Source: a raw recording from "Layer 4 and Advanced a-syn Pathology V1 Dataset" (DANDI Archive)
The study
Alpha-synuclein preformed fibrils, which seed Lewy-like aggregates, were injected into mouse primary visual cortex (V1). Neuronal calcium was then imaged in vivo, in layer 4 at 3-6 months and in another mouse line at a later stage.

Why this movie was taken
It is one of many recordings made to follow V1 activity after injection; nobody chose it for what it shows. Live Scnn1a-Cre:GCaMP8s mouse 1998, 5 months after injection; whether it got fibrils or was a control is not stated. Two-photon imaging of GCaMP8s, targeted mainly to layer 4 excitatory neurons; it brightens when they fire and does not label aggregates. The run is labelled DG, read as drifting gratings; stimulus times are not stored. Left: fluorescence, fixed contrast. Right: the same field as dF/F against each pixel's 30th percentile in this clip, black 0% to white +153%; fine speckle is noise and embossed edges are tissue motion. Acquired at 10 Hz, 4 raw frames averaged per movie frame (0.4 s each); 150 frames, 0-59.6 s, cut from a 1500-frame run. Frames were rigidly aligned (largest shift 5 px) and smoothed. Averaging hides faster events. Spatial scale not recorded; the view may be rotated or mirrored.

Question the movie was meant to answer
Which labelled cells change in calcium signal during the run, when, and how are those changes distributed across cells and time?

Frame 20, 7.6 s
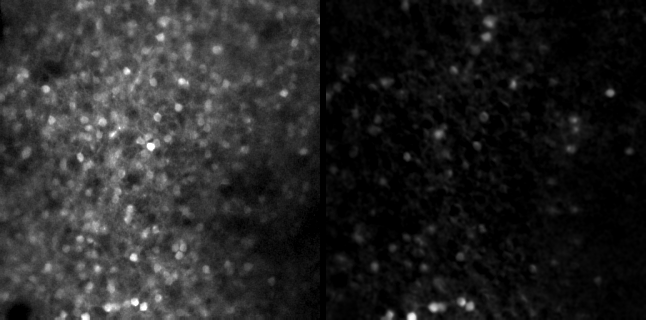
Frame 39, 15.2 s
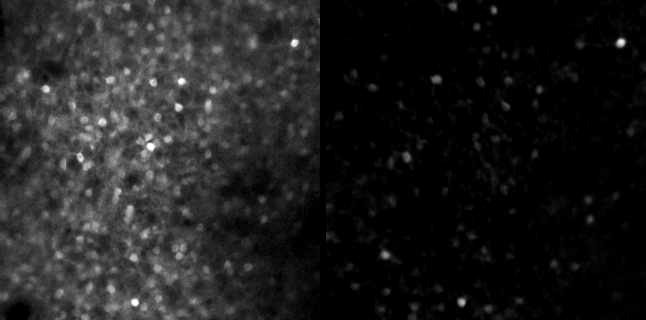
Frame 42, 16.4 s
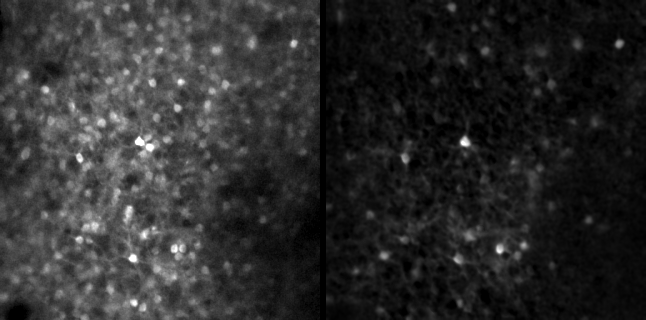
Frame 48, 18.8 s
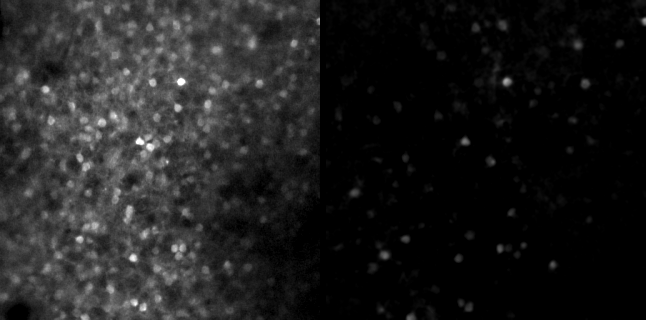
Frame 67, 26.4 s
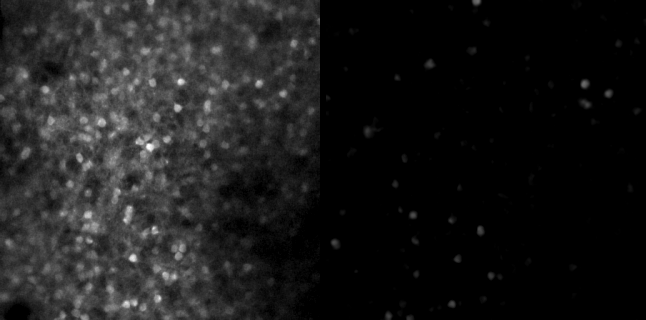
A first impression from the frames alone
Adjacent cells of the central rosette take turns over many seconds. At least three abutting somata can be told apart by position. The cell brightest in raw fluorescence leads at 3.2, 11.6 and 23.6 s, the central neuron at 16.4-18.8 and 37.2-42.4 s, and their third neighbour at 28.8-34.0 and 52.4-57.6 s. In the sampled frames one member usually dominates while those touching it are near baseline. Neighbours might be expected to share thalamic input, so turn-taking suggests different feature preferences in an intermixed map, or competition through local inhibition. Cells next to each other in mouse V1 often differ in orientation preference, which could be enough.

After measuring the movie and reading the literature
Three touching neurons partly take turns
Three touching nerve cells in mouse visual cortex lit up mostly one at a time for 36 seconds and then were often active together; once the shared rise of the whole field is removed they still tend to oppose each other, but this was the only such trio of 174 compared, and its cause is unknown.

Two tests that the claim needs cannot be run: tuning of each cell, because stimulus times are missing, and perturbation of one cell, to show competition. The plain test of turn-taking that could be run came out against it.

The rosette is a cluster of touching layer 4 cell bodies: A on the left, B above, C brightest at rest. C is clipped in about half its fluorescence pixels and ranks brightest in 73 of the first 92 frames, so I used the dF/F panel.

The listed events are real: C near 3, 11 and 23 s; A near 16 s and from 37 s; B near 29, 33 and 52-58 s. They are whole-cell rises of about 45-150%, with residual shifts of at most half a pixel. In the first 36 s only 1 of 34 active frames has two cells above 35%. After that the field becomes more active (mean dF/F 8% to 21%, 84% of 253 cells up), and 27 of 56 active frames hold two or more.

Across the clip co-activity is 28 frames against 25 expected, and no threshold or radius of 12 tried changes that. The quiet first part is unremarkable too: 34% of matched random triplets overlap as little. The test does detect real alternation: a winner-only version of these same traces gives p 0.003.

One result goes the other way. After subtracting the field mean, the trio is mutually negative in dF/F (mean r -0.28; 0 of 3000 joint shifts, 0.2% of far triplets as low), and more weakly in fluorescence (-0.21, p 0.055). So there is relative turn-taking beneath a shared rise, though A and C are positive late (+0.32). It was chosen by eye, and it is one of 27 near triplets here; 0 of 147 in five other movies match it in dF/F, 2 of 147 in fluorescence. It is no rule for neighbours, who are on average slightly more alike than distant cells.

Processing could contribute: dF/F is cut at 0% and 153%, 0.4 s averaging hides fast order, 60 of 150 s were shown, and there was blur near 36-40 s. None of it explains cell-specific events.

The likeliest account is adjacent cells with different preferences under a common gain. That is inferred. Mixed preferences among neighbours are published, including layer 4 (PMC5078743), with weak clustering; locomotion responses in layer 4 are too. Competition is untested. The record is silent, and no paper for the dataset was found.

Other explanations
1) Competition through local inhibition (about 6%). For: field-corrected mean r -0.28; late A-B -0.65, B-C -0.55. Against: A-C +0.32 late; 13 frames with all three active; absolute overlap at chance; no such triplet in 5 other movies. Decisive test, perturbing one cell, cannot be run.
2) A chance extreme picked by eye (about 15%). For: post-hoc choice; F panel only p 0.055; few events per cell; shift tests assume a stationary recording and the field changes at 37 s. Against: dF/F joint shift 0 of 3000, and same sign in both epochs.
3) Display, motion or processing artefact as the sole cause (about 4%). C clips in raw; the right panel is cut at 0% in about 32% of ROI pixels and A reaches the 153% ceiling (3.4%), which can distort correlations; blur at 35.6 and 38-40 s. Against: events are whole-soma and cell-specific, residual shifts <=0.5 px.
4) Neuropil bleed or regression bias: removing a field mean makes correlations more negative on average, but far triplets had the same removal and centre on -0.03.
5) A fixed 12.4 s A-to-B sequence: r 0.73, but 9% of random pairs reach it.

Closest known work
Nearest: PMC5078743 (opened passages): two-photon V1 imaging including layer 4; different preferred orientations mixed horizontally, weak vertical clustering. Same: neighbouring layer 4 cells can differ. Differs: anaesthetised, tuning measured, no timing of a trio. Left as new: only one trio whose field-corrected activity is mutually negative, cause unknown.
PMC4974656 (opened passages): alert mouse V1, tuning similarity falls with distance (about 40 um) despite diversity. Same: weak local similarity. Differs: tuning known.
PMC7604497 (opened passages): model of single-neuron perturbation, citing Chettih and Harvey 2019 on feature-specific suppression. Same: competition idea. Differs: theory of perturbation, not passive imaging. PMC6682407 (Chettih and Harvey) not available.
PMC5030095 (opened passages): locomotion responses in V1 layers 2/3 and 4; relevant to the late gain.
PMC8643497 (opened passages): striatal fibril seeding, somatosensory cortex; pairwise correlations raised during whisking. Differs in area and question.

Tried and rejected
Raw-brightness ranking: rejected, C is clipped and statically bright. My first draft called the cells independent and the pattern chance: corrected, because the field-corrected triplet test came out against it. A 12.4 s A-to-B sequence: 9% of random pairs match and population vectors do not recur at that lag. Same field in other movies of mouse 1998: not matched. Neighbour avoidance as a general rule: absent. A first crop at the wrong rows was discarded. Not runnable: tuning from stimulus logs, perturbation, the raw 10 Hz run.

